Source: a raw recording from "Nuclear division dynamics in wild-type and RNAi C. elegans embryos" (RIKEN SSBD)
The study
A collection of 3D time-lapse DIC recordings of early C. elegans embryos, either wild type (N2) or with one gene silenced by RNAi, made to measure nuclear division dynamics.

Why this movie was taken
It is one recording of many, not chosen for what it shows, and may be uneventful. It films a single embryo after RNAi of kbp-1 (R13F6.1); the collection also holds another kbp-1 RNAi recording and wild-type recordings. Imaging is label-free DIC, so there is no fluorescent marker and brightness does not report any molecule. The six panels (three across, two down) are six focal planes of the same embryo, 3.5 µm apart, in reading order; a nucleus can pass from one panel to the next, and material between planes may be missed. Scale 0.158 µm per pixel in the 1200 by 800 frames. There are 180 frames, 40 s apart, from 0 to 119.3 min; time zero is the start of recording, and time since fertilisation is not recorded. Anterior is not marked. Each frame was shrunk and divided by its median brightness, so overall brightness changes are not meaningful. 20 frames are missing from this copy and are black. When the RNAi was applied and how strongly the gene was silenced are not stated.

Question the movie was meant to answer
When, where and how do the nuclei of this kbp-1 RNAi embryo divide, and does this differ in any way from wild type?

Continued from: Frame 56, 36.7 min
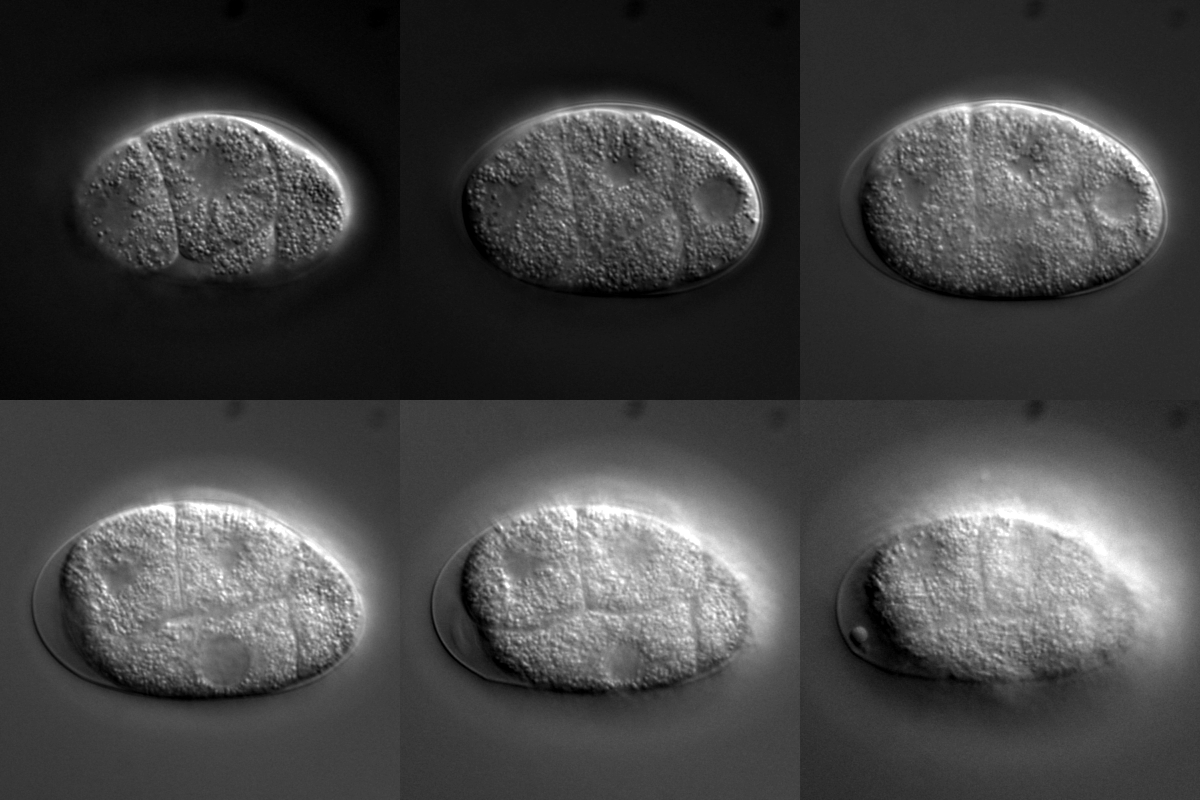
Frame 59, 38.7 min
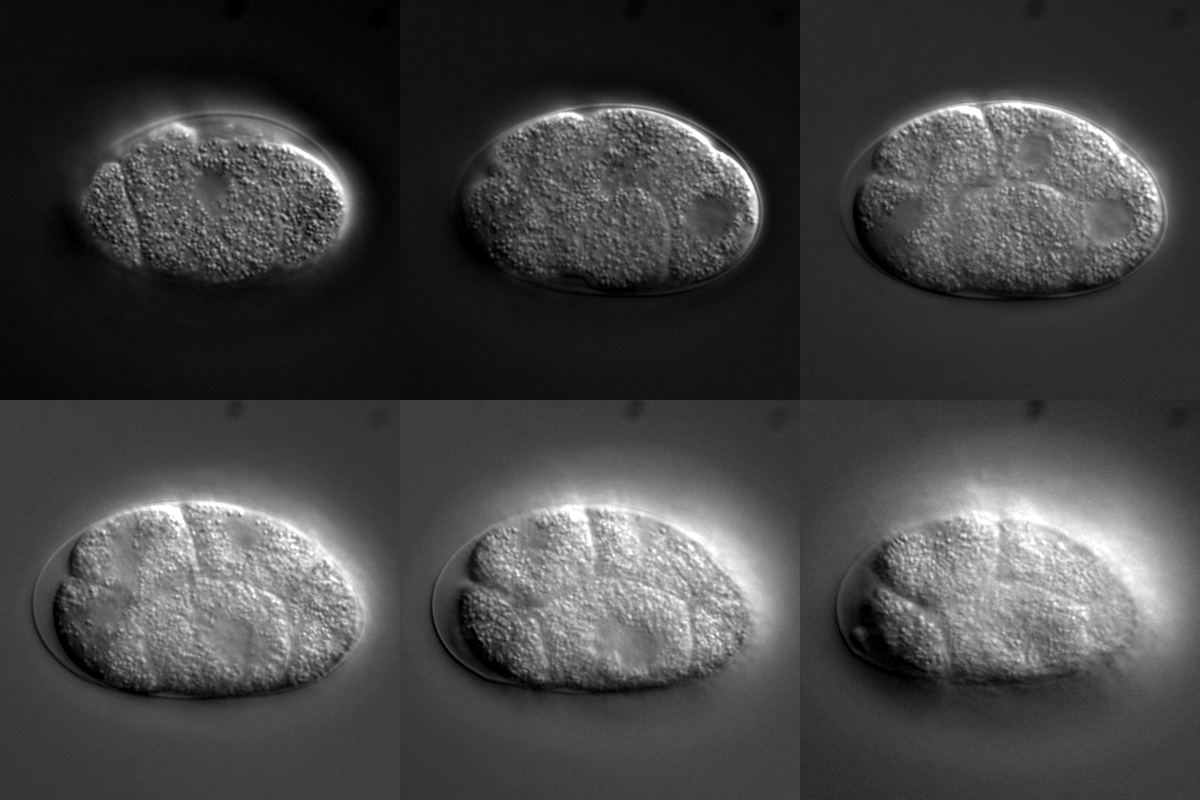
ABa and ABp are completing division, and their daughters are skewing in opposite directions. ABa is indented by 38.0 min, and by 38.7 min a deep furrow separates a daughter that has moved into the anterior space, alongside EMS. That furrow shows ABa's spindle was partly in the viewing plane, so my earlier "steeply tilted" was too simple.

The ABa–ABp boundary moves about 5 µm anteriorly in the shallowest plane but 2 to 3 µm posteriorly in the deep planes. This resembles the wild-type chiral skew, in which the left daughters move forward, probably through rotating cortical actomyosin flow. If so, the shallow side is the left.

In ABp, a rounded disc about 6 µm across appears in the third plane, probably a daughter nucleus, with a fainter zone shallower. ABp's own partition is not clearly resolved, and no bridge is evident.

EMS and P2 remain in interphase or prophase. EMS now bulges into the ABp lineage, and its nucleus moves about 4 µm dorsally, probably displaced by ABa's daughter.

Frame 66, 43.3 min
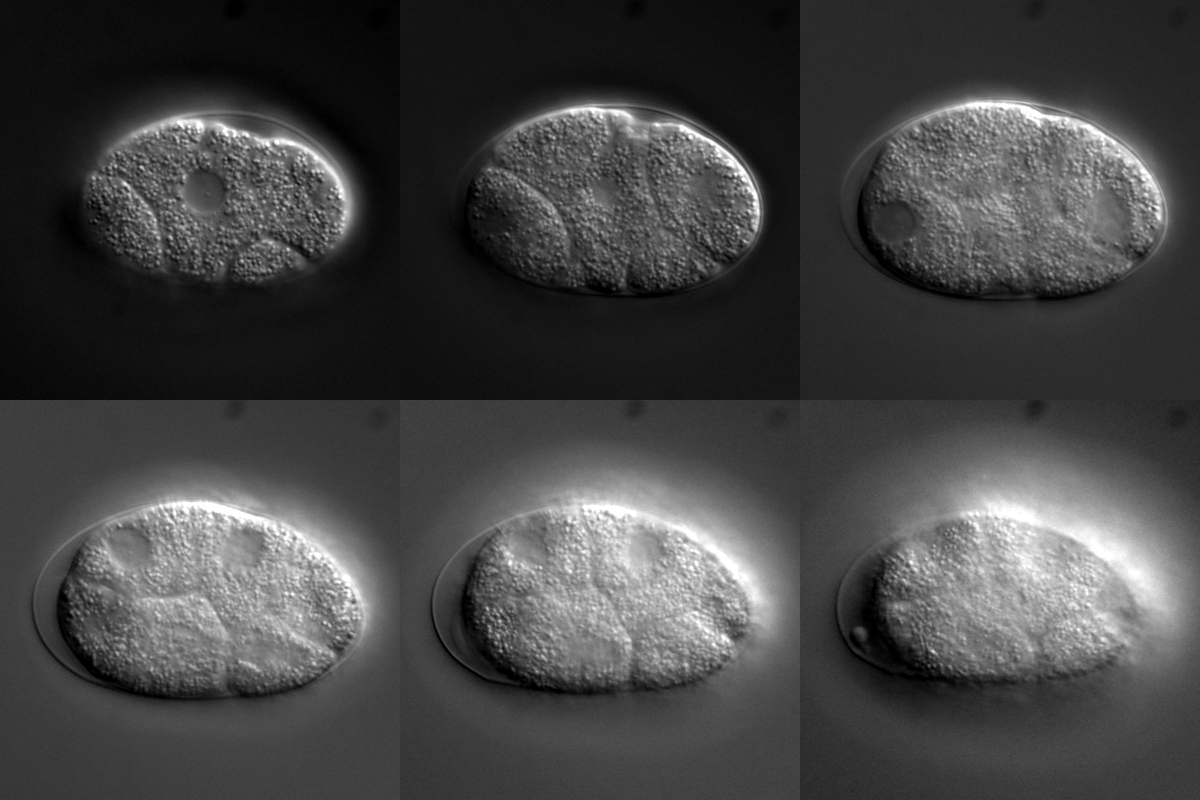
The embryo now appears to have seven cells: the four AB granddaughters are in interphase, EMS has just divided, and P2 has not. Each AB granddaughter has one smooth nucleus. ABpl's lies in the shallowest plane and ABpr's in the fourth and fifth, settling the ABp division that was unclear at 38.7 min. ABal's and ABpl's nuclei each sit about 5 µm anterior to their right-hand sisters' and shallower, supporting the wild-type chiral skew and the shallow side as left. ABal also expands into the shallow planes, bulging against ABpl.

EMS loses its nuclear outline around 40 to 41.3 min, and by 42.7 min a partition crosses it. Anterior MS and posterior E are therefore separated roughly along the long axis, as expected if P2's Wnt signal oriented the spindle; their fates cannot be seen. P2's nucleus is now a blurred, elongated zone, perhaps approaching mitosis. This order matches wild type, and no micronucleus or bridge is evident, so a strong kinetochore defect remains unlikely.

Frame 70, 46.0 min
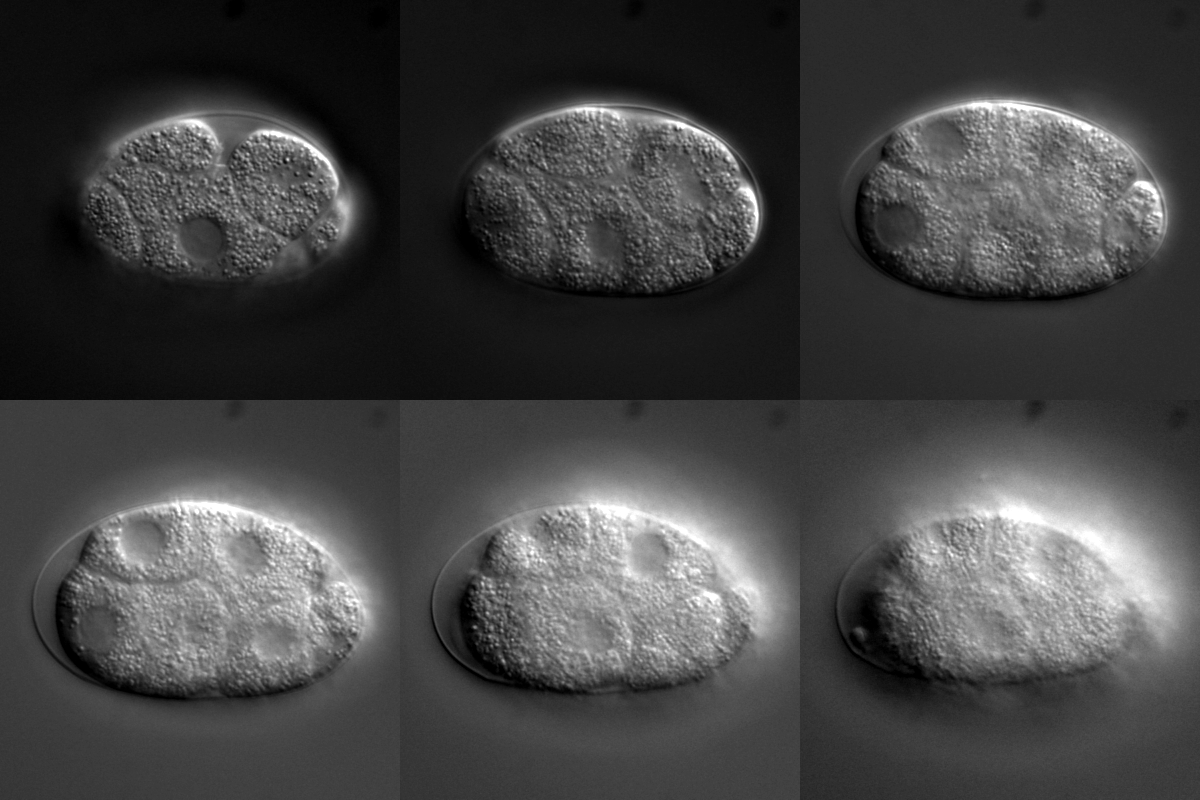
P2 has divided into C and P3, bringing the embryo to eight cells. The posterior end is notched by 44.7 min, and by 45.3 min a small cell sits at the posterior pole beside a clearly larger dorsal one. This unequal split fits a polarised germline precursor whose spindle shifts toward the P3 side. C's nucleus is only a vague clear zone, whereas MS and E now show discs, as expected from EMS dividing first. No bridge or micronucleus is evident, so still no sign of KBP-1 loss.

The cells also roll together about the long axis, mostly after 44.0 min. ABpl's nucleus moves about 7 to 8 µm ventrally in the shallowest plane, ABar's becomes shallower, ABpr's deeper, and ventral E leaves the shallowest plane. The probable polar body barely moves, suggesting rotation inside the eggshell. P2's division and cell packing may drive it, although passive settling is possible. Part of ABpl's displacement is therefore whole-embryo rolling rather than its own migration.

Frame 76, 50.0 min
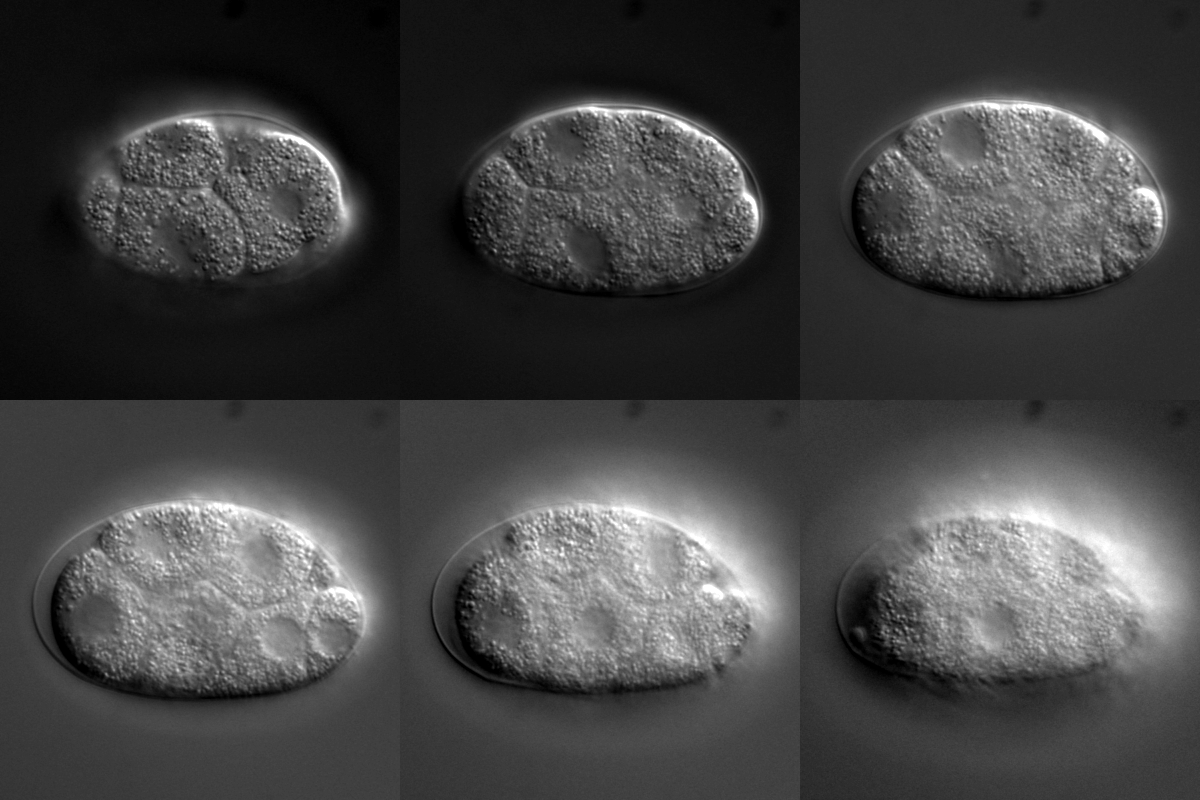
The embryo stays at eight cells while P2's daughters return to interphase. C's vague clear zone becomes a distinct, granule-free disc by 49.3 to 50.0 min, and P3 now has a single smaller one, beside E's nucleus. Both have therefore rebuilt their envelopes. No extra nucleus is evident in either, so the fourth round of divisions also gives no clear sign of kinetochore failure.

C also settles against its neighbours: the dorsal cleft separating it from probable ABar gradually closes. This probably reflects loss of mitotic rounding and spreading adhesion.

The cells continue to roll, more slowly. ABar becomes clearer in shallower planes, while ABpl, ABal and MS sink slightly; the probable polar body stays put, again arguing against refocusing.

The AB granddaughters have not visibly divided. ABpl's nucleus looks less regular in the shallowest plane and its border bulges into C by 49.3 min, perhaps early mitotic rounding, but its disc persists one plane deeper, so sinking could explain the blur.

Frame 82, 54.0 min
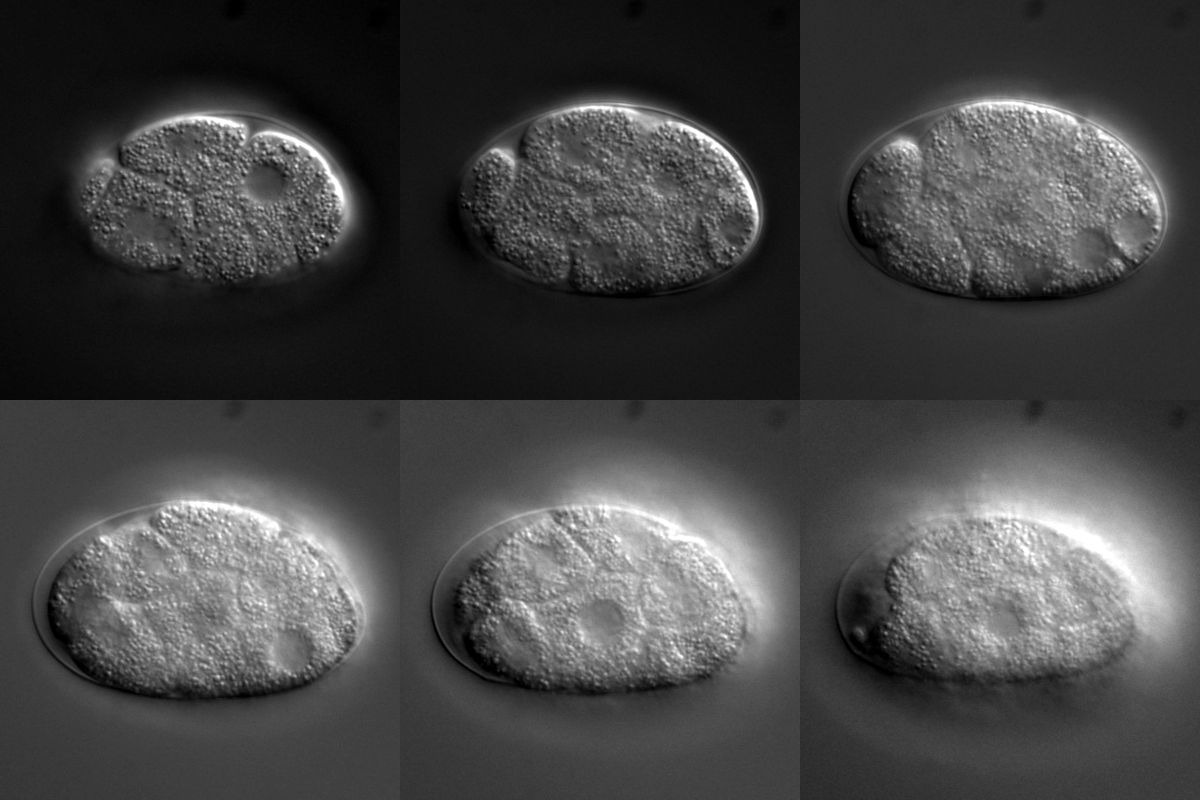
The AB lineage has entered its next round of mitosis and is now in cytokinesis, while C, P3, E and MS stay in interphase. ABpl loses its nuclear outline by about 52.0 min, and those of ABar and ABpr fade over 51.3 to 52.7 min, so this near-synchrony preserves wild-type lineage timing. ABpl's breakdown makes early mitosis more likely for its irregular shape at 49.3 min.

By 54.0 min a ventral notch and new border split the former ABpl region, with a clear zone on either side, probably re-forming daughter nuclei. A rounded cell, probably an ABal daughter, bulges beneath a new anterior cleft, and the C–ABar cleft reopens, consistent with mitotic rounding. Not every partition is resolved, so twelve cells are likely but unconfirmed. No bridge or micronucleus is evident.

C's nucleus shifts dorsally and shallower, P3's rises from planes 4–5 to 2–3, and E's also becomes shallower, while MS stays deep. Local displacement by dividing AB cells probably contributes, since rolling alone would not explain this.

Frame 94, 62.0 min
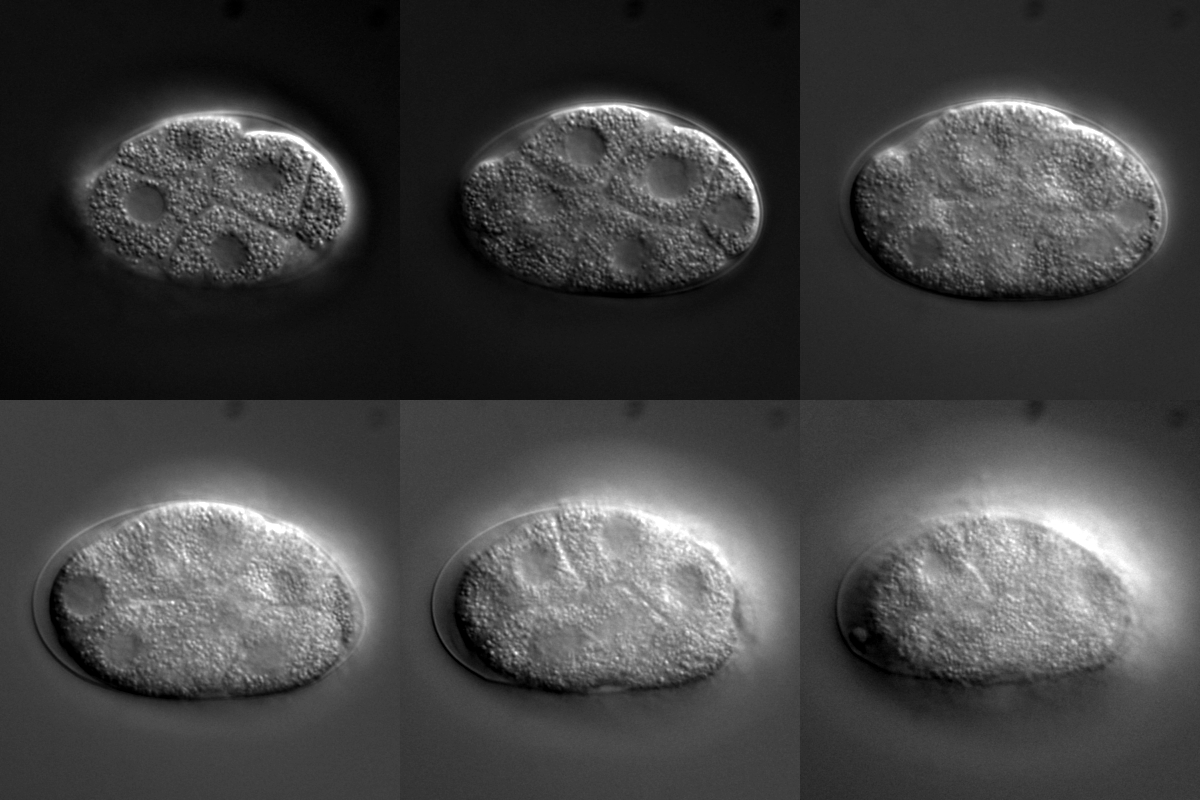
The AB lineage has finished its fourth division, and MS and probably E are now in mitosis while C and P3 stay in interphase. AB daughter nuclei sharpen one after another from 56.7 min, and by 62.0 min about eight discs can be followed through the planes, making the twelve-cell stage likely. Each AB daughter appears to have one rounded nucleus, without obvious fragments or bridges, so chromosomes probably still attach and segregate well enough.

MS keeps a sharp nucleus until about 58.7 min. It becomes broader and fainter at 59.3 to 60.0 min and is replaced by a clear zone stretched along the long axis by 62.0 min, suggesting envelope breakdown and a spindle laid along that axis. E's nucleus shifts slightly anteriorly and deeper, then blurs over the same interval. No MS or E partition is clear. Following AB but preceding C and P3 fits wild-type lineage timing.

C's nucleus grows from about 7 to 8 µm and sinks toward the second plane. The anterior cleft closes as AB cells lose mitotic rounding and probably spread their contacts.

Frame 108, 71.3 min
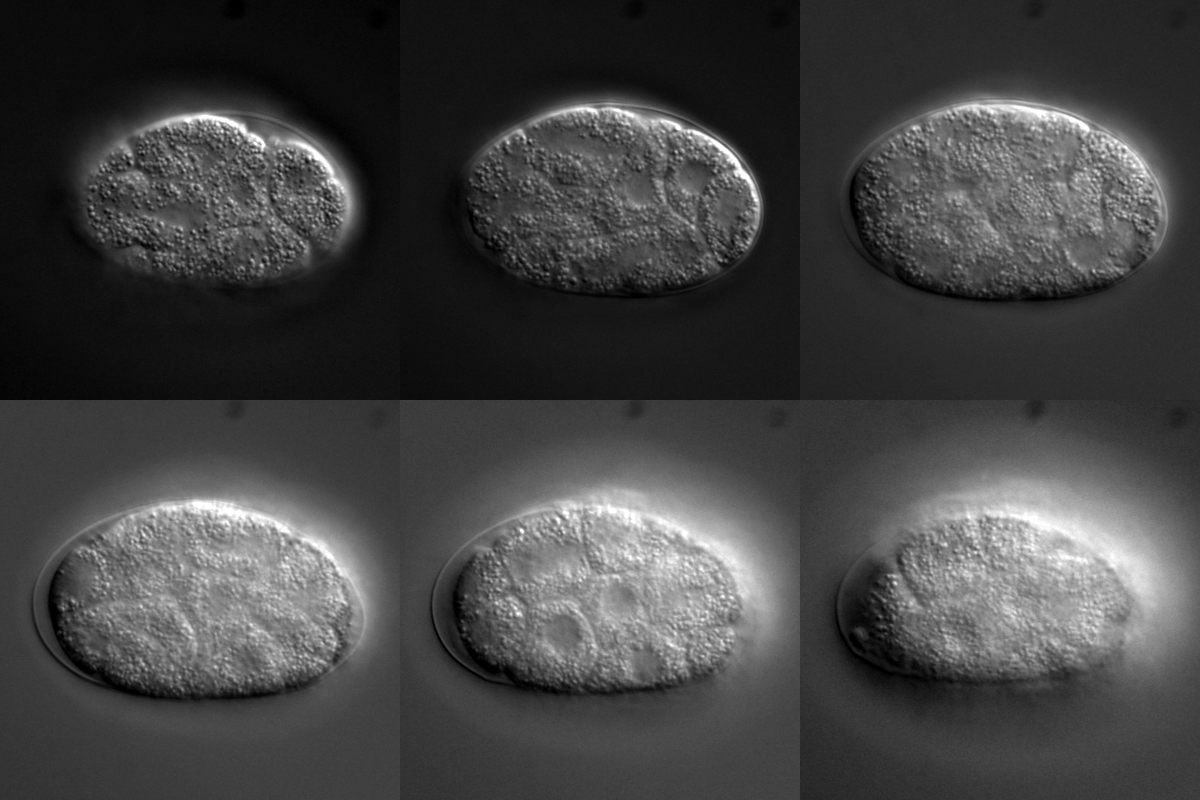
MS, E and then C have divided, P3 has entered mitosis, and the AB lineage has begun its fifth round. New borders cross the former MS and E regions by 63.3 min, and by 66.6 min rounded nuclei lie within smaller cells in the deep planes, confirming that both were in mitosis at 62.0 min. C keeps its nucleus at 64.0 min but loses it by 66.0 min. A partition crosses its former nuclear position by 68.0 min, and discs flank it by 71.3 min, separating Ca from Cp roughly along the long axis.

P3's nucleus, at the posterior pole, stays sharp until about 68.6 min, spreads and fades at 70.0 min and is only a vague zone by 71.3 min, so its envelope has probably broken down three to five minutes after C's. Several AB nuclei persist until 68.0 min, then turn into broad, elongated clear zones, probably spindles at differing stages. MS- and E-lineage nuclei remain distinct, preserving the expected lineage timing.

The dorsal cleft opens as C rounds and narrows afterwards, probably through renewed adhesion. No bridge or fragmented nucleus is evident, so a strong kinetochore defect remains unlikely.

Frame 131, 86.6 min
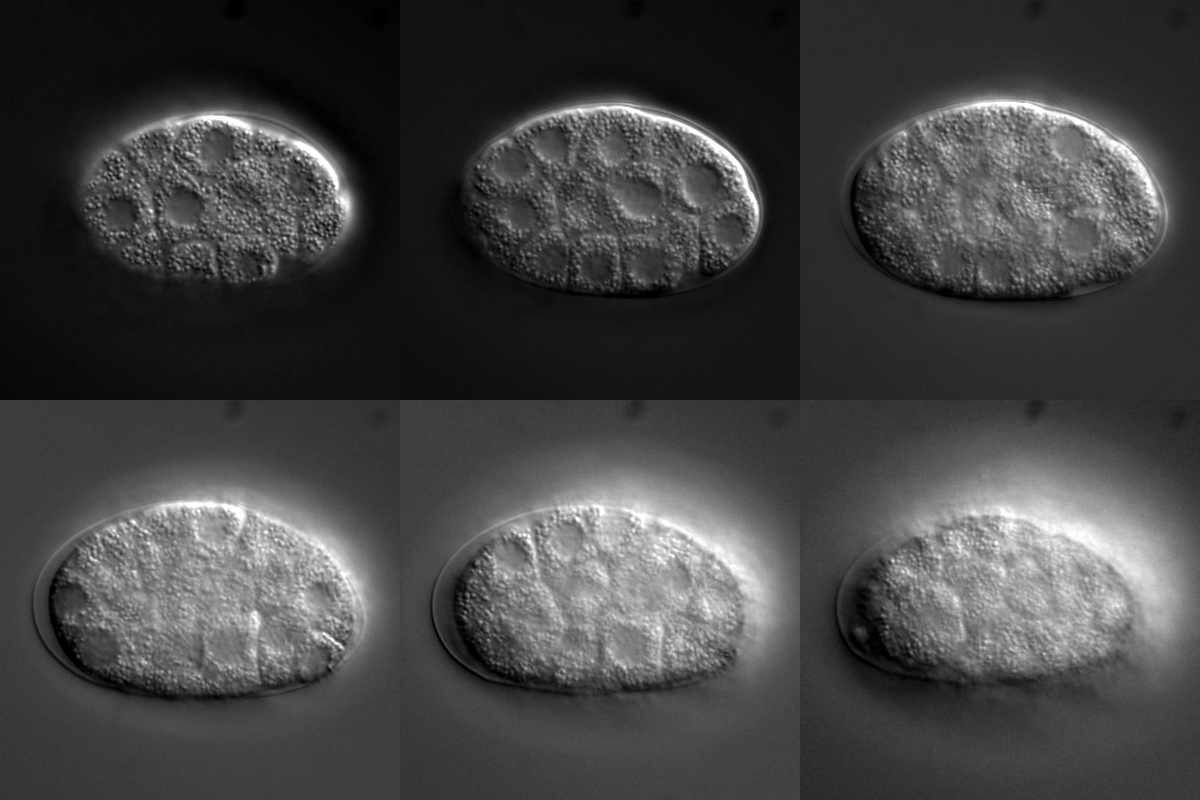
P3 has divided, the AB lineage has completed its fifth round, and the two MS daughters have just gone into mitosis, leaving the embryo at about 24 cells. A notch cuts in beside P3 at 72.6 min and sets off a small cell at the posterior ventral pole, probably the germline precursor P4. Its larger sister D lies at the posterior pole and shows its own nucleus by 78.0 min, another unequal P-lineage division.

The elongated AB clear zones give way to rounded nuclei from about 75 min, sharpest by 81.3 to 86.6 min; the second plane alone now holds about ten. Most measure roughly 6–7 µm, slightly smaller than the previous generation's, as expected when each nucleus draws on less cytoplasm. Each resolved cell has one disc, without evident fragments or bridges, so kinetochore function still looks sufficient, though mild aneuploidy would be invisible.

Two deep nuclei, one anterior-ventral and one central, probably MSa and MSp, stay sharp to 82 min and fade together at about 84 to 85 min. That is roughly 22 min after MS divided, as in wild type (22–24 min, PMC4152275). The probable E daughters, ventral and boxy, keep sharp nuclei. The dorsal cleft closes as post-mitotic cells spread their contacts.

